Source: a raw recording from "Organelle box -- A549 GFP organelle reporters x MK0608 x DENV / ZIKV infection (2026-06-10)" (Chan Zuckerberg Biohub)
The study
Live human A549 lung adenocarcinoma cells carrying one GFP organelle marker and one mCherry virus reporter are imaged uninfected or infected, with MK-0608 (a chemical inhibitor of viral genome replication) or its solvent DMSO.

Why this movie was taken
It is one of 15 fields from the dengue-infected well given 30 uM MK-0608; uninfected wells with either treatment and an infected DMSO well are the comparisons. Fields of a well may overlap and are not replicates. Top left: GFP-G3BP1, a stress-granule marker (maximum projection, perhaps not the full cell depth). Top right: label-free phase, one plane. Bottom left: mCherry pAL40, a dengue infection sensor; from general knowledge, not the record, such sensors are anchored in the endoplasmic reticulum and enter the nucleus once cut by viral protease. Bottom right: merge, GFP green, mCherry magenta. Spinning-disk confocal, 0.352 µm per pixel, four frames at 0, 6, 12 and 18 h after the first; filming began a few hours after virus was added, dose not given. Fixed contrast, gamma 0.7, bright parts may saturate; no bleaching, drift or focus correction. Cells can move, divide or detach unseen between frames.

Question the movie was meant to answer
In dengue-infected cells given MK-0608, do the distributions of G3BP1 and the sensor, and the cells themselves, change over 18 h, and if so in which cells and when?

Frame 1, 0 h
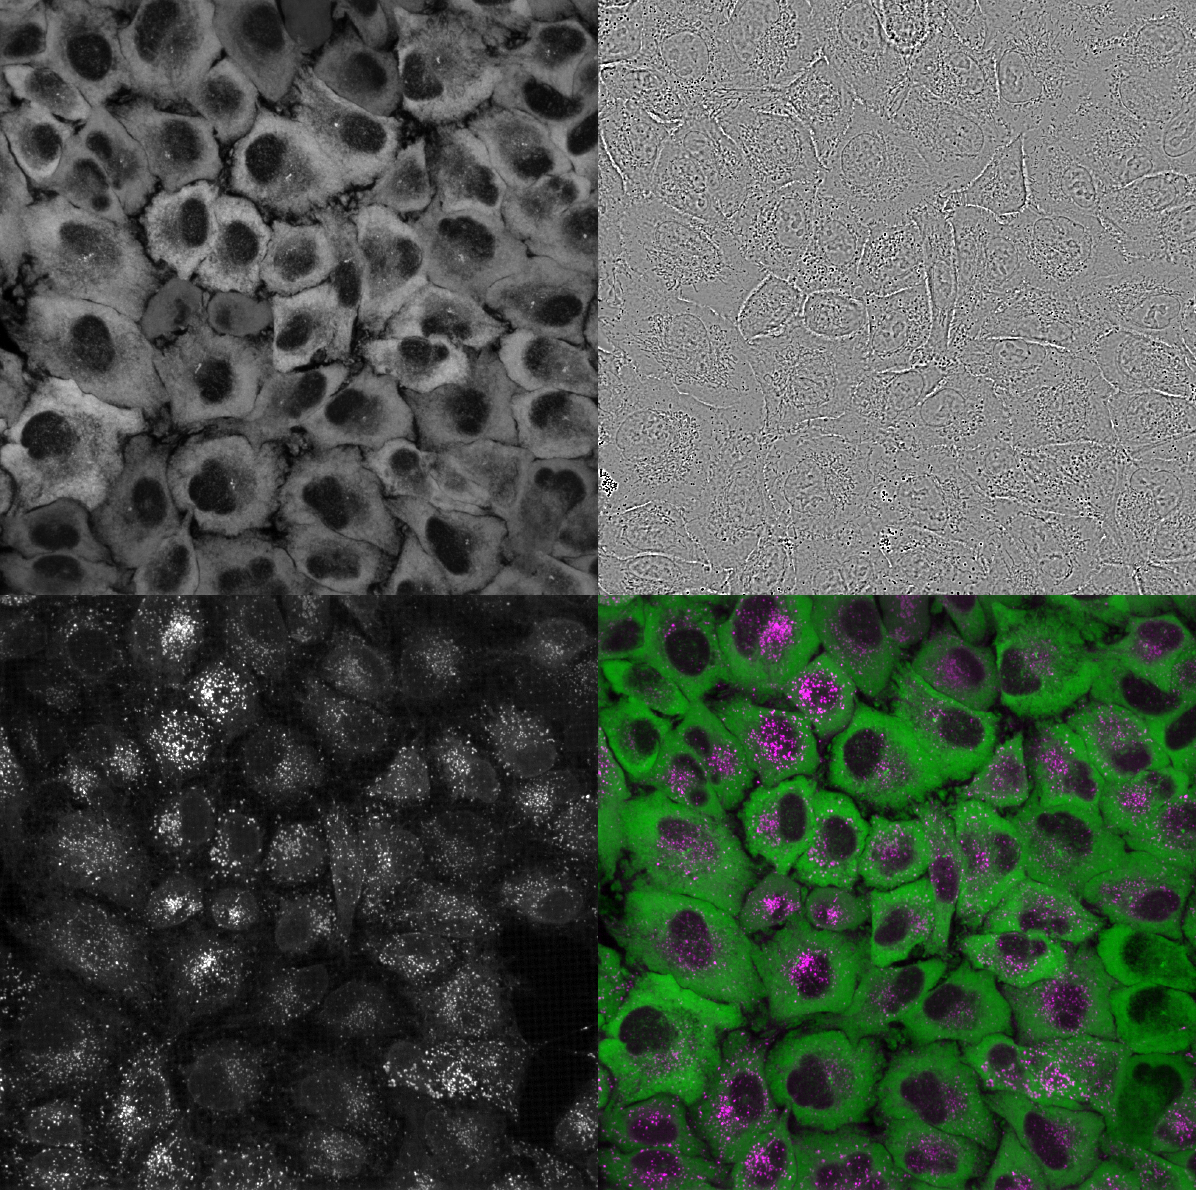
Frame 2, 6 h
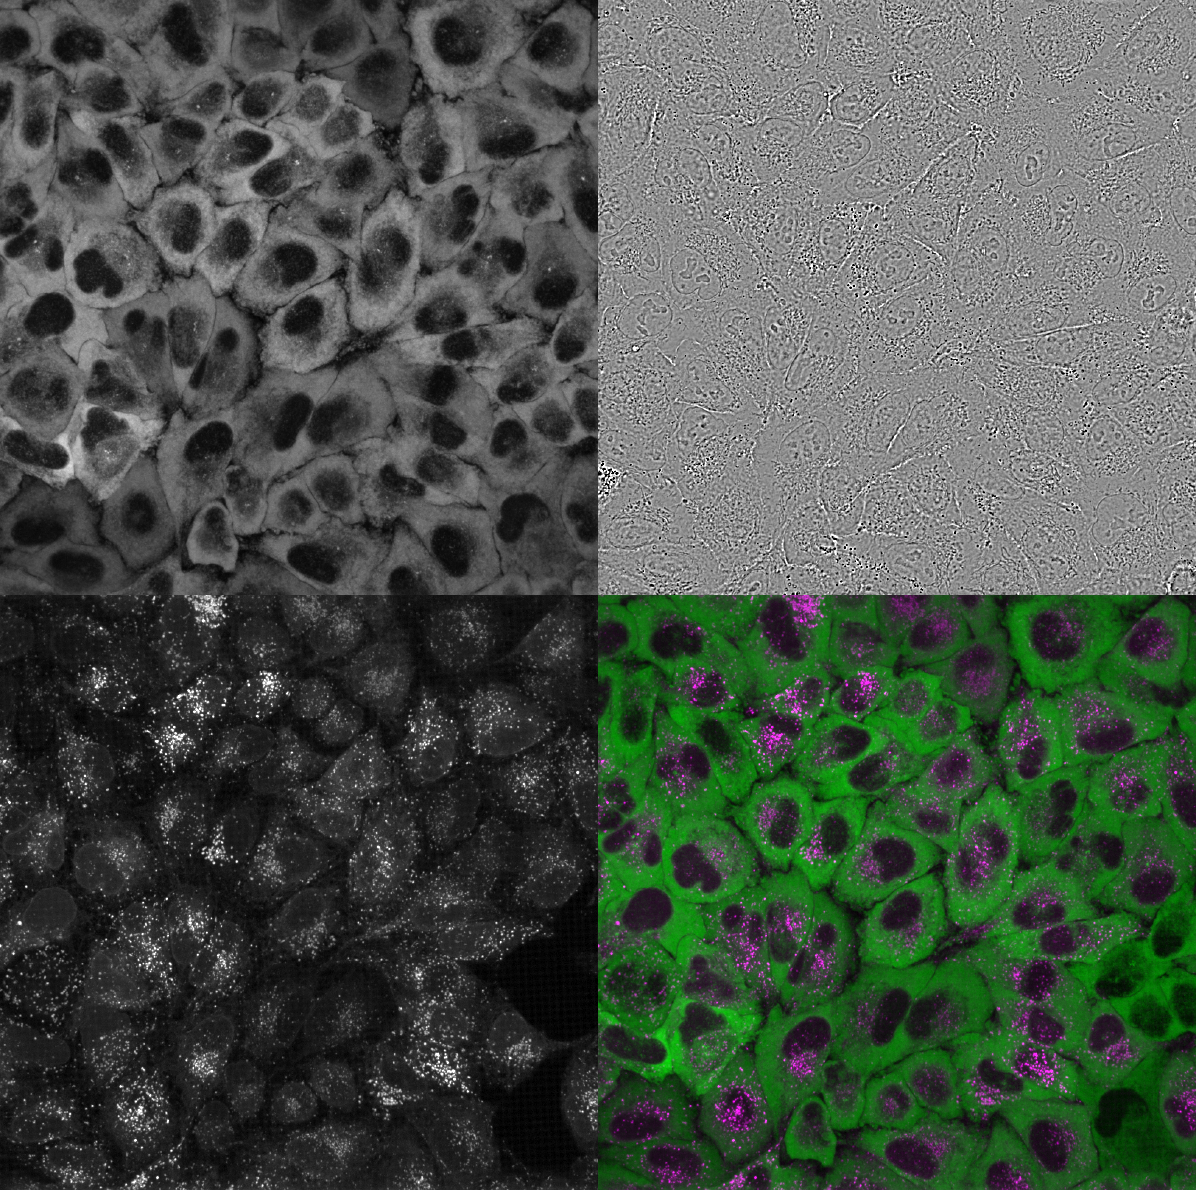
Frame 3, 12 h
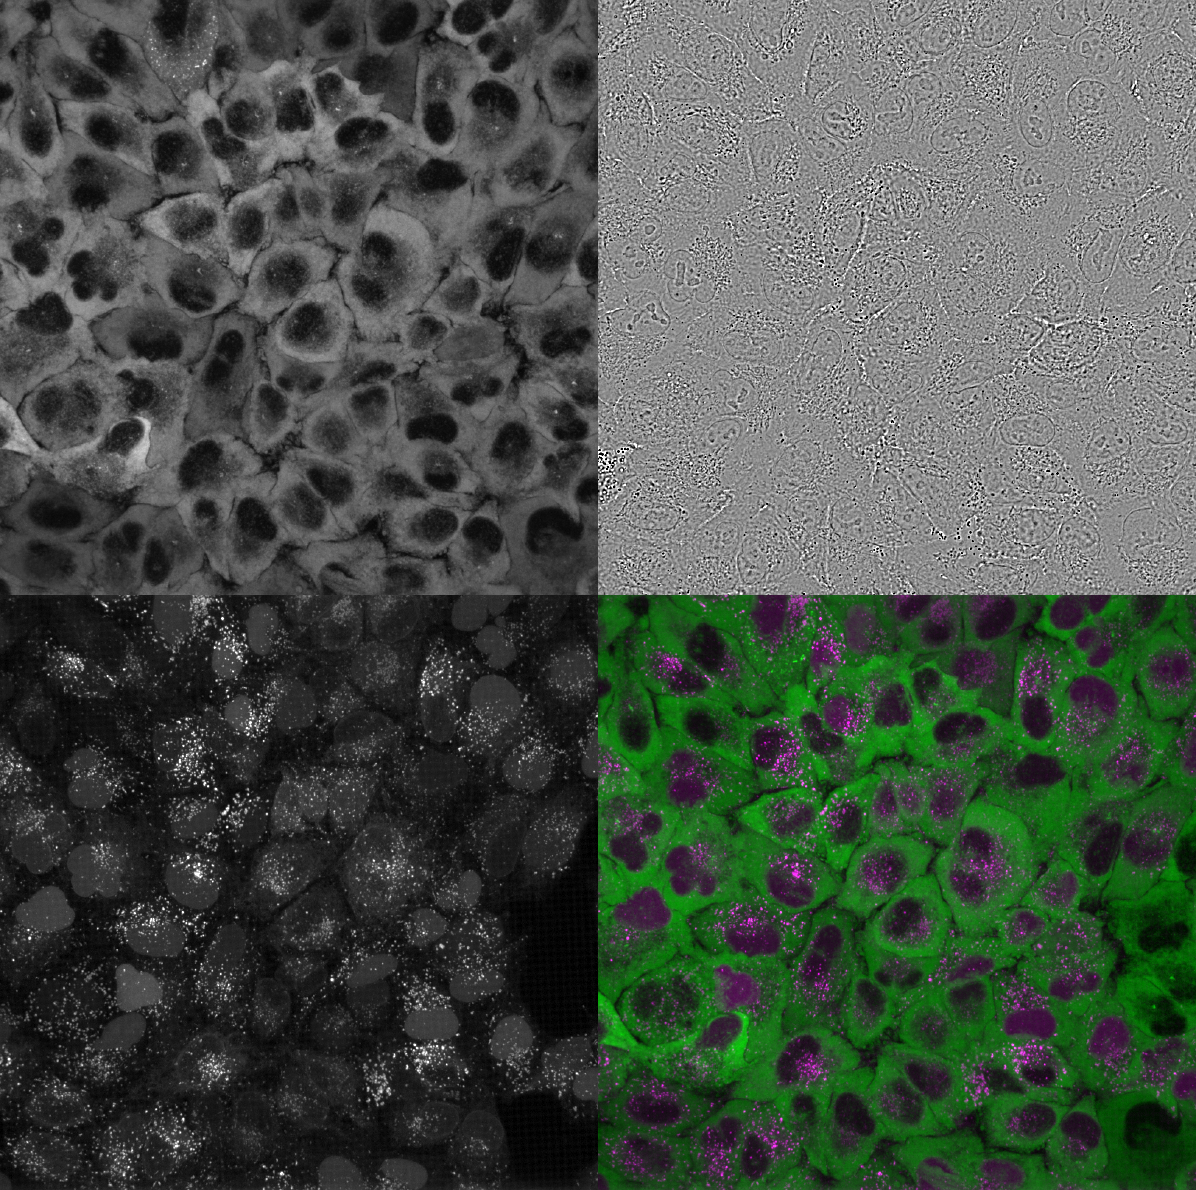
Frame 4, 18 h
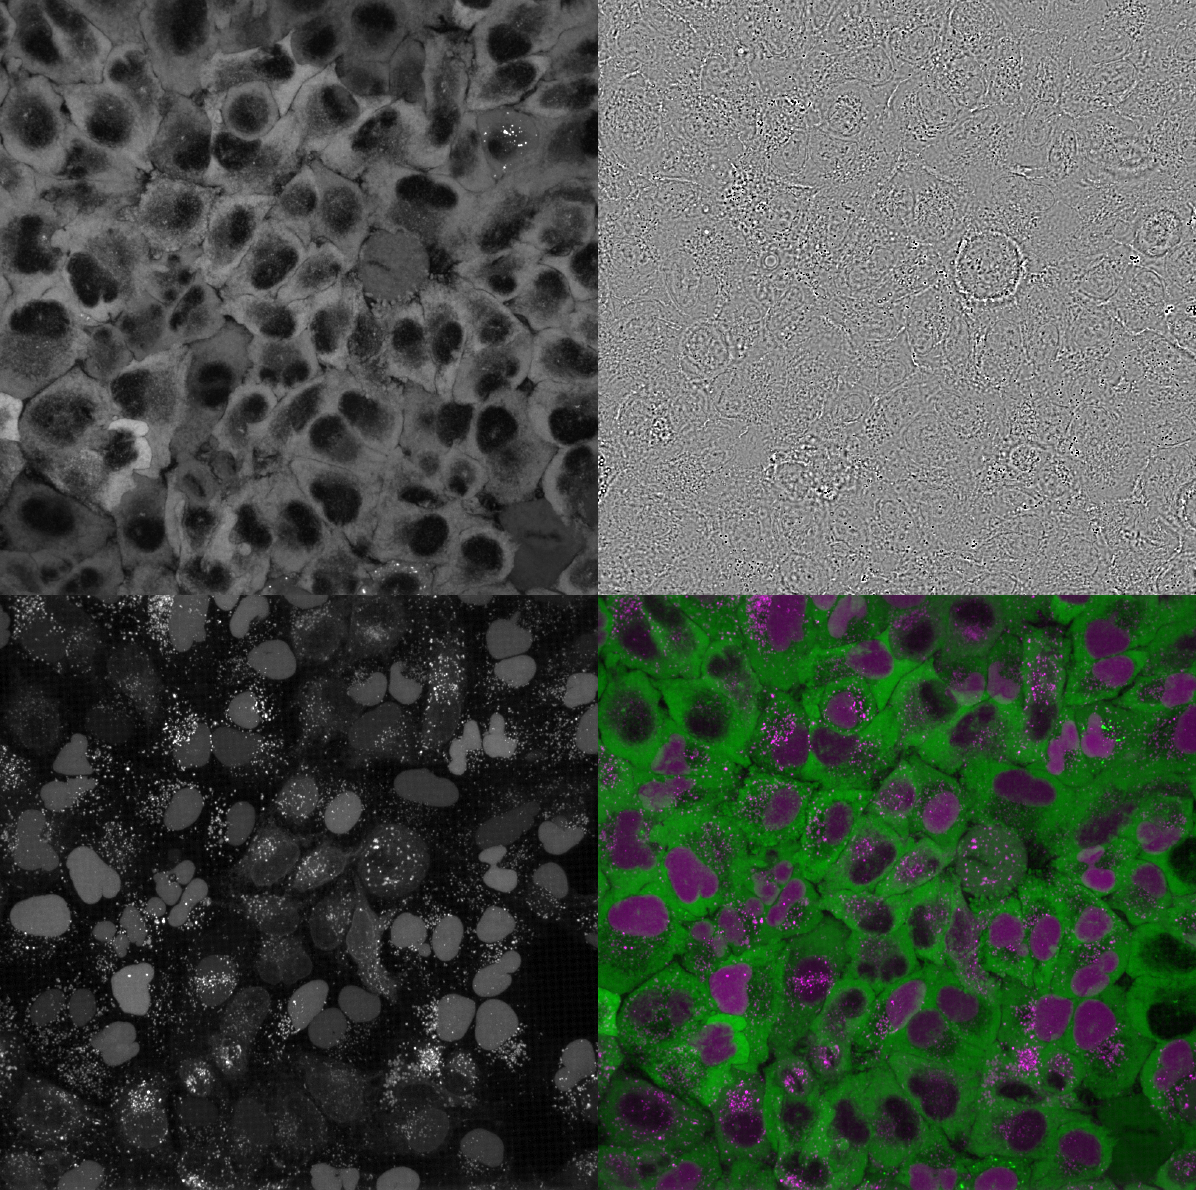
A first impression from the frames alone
Protease-like sensor cleavage breaks through MK-0608 late, leaving filled and unfilled cells side by side. Frames: sensor is mainly cytoplasmic at 0 and 6 h. Roughly a third of sensor-expressing nuclei are filled at 12 h and about two thirds at 18 h, and some early ones brighten further. Filled and clearly unfilled nuclei touch each other, and filled nuclei differ in brightness. By the notes, infected DMSO fields fill by about 6 h and uninfected fields do not fill. Inference: either residual genome copying passes a threshold at different times in different cells, or protease made from incoming genomes slowly builds up cut sensor without replication. The first predicts accelerating nuclear signal and rising viral RNA, the second slow, near-linear filling scaled to virus dose. The 'drug-blocked' state may therefore still contain enough protease to act on the host cell.

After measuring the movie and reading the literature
Dengue sensor fires late despite replication blocker
In dengue-infected cells given the replication blocker MK-0608, a sensor thought to report viral protease still filled 62 of 103 measured nuclei by the last frame, roughly 10 hours later than in one infected field without the drug; why it still fires was not tested.

What was not tested comes first. No viral RNA, protease, inhibitor dose or re-dosing is in these data, so the cause is inferred. The one kinetic test possible gave different answers in the two fields.

When dengue infects these cells, its protease is expected to cut an mCherry sensor loose from the endoplasmic reticulum, and the freed part gathers in the nucleus. MK-0608 should prevent this by stopping genome copying. Here it only makes it late.

At 0 and 6 h the sensor lies in spots and haze outside the nucleus. Filled nuclei number 0/48, 2/58, 13/53 and 30/51 at 0, 6, 12 and 18 h. The first reader's third and two thirds are a little high; the 12 h share depends on the cut-off (8-30%), the 18 h share less (49-63%). The cytoplasmic ring halves while total red stays constant, so signal moves. Two of two nuclei followed by eye keep brightening.

A second field of the same well repeats this (32/52 at 18 h). Three uninfected fields, two with MK-0608, give 7/549 positives with held-out thresholds and no progressive rise. One infected DMSO field reaches 16/29 at 6 h and 33/41 at 12 h. Infection is therefore associated with filling, and drug, ageing, filming or projection alone do not produce it. The lag behind DMSO is about 9-11 h, with an interval of 6-14 h at 18 h. It rests on one field and one well each, and the DMSO field began dimmer.

Why it is late is open. The simplest reading is residual genome copying, about 60%. The main field rises in a way exponential growth fits best, but D_3_1 fits a lagged line or quadratic better, and one followed nucleus rises almost linearly. Because nuclear sensor is a running total and cells start at different times, curve shape cannot separate residual copying from protease made from incoming genomes. Published potency makes incomplete inhibition plausible: EC50s of 5-15 uM on other flaviviruses, 1.7 log10 less Zika RNA at 22 uM; but 11 uM almost abolished Zika antigen in one assay. Drug loss, late addition and lower dose per cell also remain.

Brightness differences among filled nuclei are the same in DMSO. The claim that 'drug-blocked' cells carry enough protease to act on the host is untested.

The record reports no result. The nearest opened paper, FlavER, shows progressive nuclear entry and per-cell timing without this drug in the passages read. What is new is only this drug arm. Practically, infected cells in these two MK-0608 fields should not be treated as protease-free after about 12 h.

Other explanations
1. Protease made from incoming genomes without replication, about 20%. For: translation is not the drug's target; lagged-linear or quadratic fits suit D_3_1, and one tracked nucleus rises almost linearly. Against: nearly nothing in 100 nuclei at 6 h (2/58 and 0/42), then 62/103 by 18 h; an unlagged straight line fits both MK-0608 fields badly (misfit 31.0, 54.8), as does exponential growth in D_3_1. A translation or import lag rescues it.
2. Drug loses effect (depletion, slow activation, late addition, resistance), about 13%. Overlaps the best explanation; needs re-dosing, not available.
3. Lower effective virus dose per cell or another well difference, about 6%. Well D3 is denser (48 vs 37 nuclei measured at frame 1); the single DMSO field starts with much dimmer GFP and red (0.081 and 0.0285 vs 0.191 and 0.0704). The expression-normalised delay is similar, but wells are not replicated.
4. Non-viral nuclear entry (drug, light, division, crowding, autophagy), about 1%: 7/549 in uninfected fields without a rise (images).
Unfilled neighbours may be uninfected, later infected, or below threshold; not separable here.

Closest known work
Nearest: PMC9640912 (opened, passages read): FlavER, an ER-anchored protease-cut reporter in dengue-infected U2OS cells; nuclear entry from about 8 h after infection and rising, half-times for 23 single cells, none in mock. Same: sensor type, progressive nuclear filling, per-cell timing. Different: no MK-0608 arm in the passages read; it proposes antiviral screening. Left as new: only the late filling under MK-0608 in A549 cells, in two fields of one well.
PMC4862633 (opened, passages read): 7-deaza-2'-C-methyladenosine (taken to be MK-0608, general knowledge) on Zika; dose-dependent RNA reduction, action at onset of RNA synthesis, delayed disease in mice. Same drug and delay; different virus, cells, bulk readout.
PMC5697845 (opened, passages read): dengue protease-activated reporter that registers inhibition by antivirals; bulk readout in the passages read.
PMC11271582 (opened, passages read): NS4B inhibitors and replication organelles; no single-cell timing in the passages read.
PMC12928577 (not opened, abstract opening only): nucleoside analogue screen against dengue.

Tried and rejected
Measurements against or not supporting the reading: curve fits disagree between fields. D_3_1 has 2/37 'filled' at 0 h and 0/42 at 6 h, so the scorer makes occasional errors. Neighbour clustering is weak in the main field (0.65 vs 0.51 expected, p=0.007, several tests uncorrected) and absent in D_3_1 (p=0.56). Only 3 of 13 close pairs are mixed. Spread in filled-nucleus brightness equals DMSO, so it says nothing about the drug. The delay at 18 h is loose (6-14 h).
Red-only counting, independent of GFP: not usable as a fraction because spot clusters are counted (20-33 objects in uninfected fields); its area rises in the same frames (0.070, 0.129, 0.180 at 6, 12, 18 h in main), but already reads 0.082 at 0 h and up to 0.102 in an uninfected field.
G3BP1 granules: loose threshold caught texture in nearly all cells; strict one gave 2/30 filled and 0/21 unfilled at 18 h, and uninfected fields also have granules: no conclusion.
Whole-field tracking across 6 h gaps was not attempted. Two further movie folders (other3, other10) lay on disk beyond the five permitted opens and were not used.

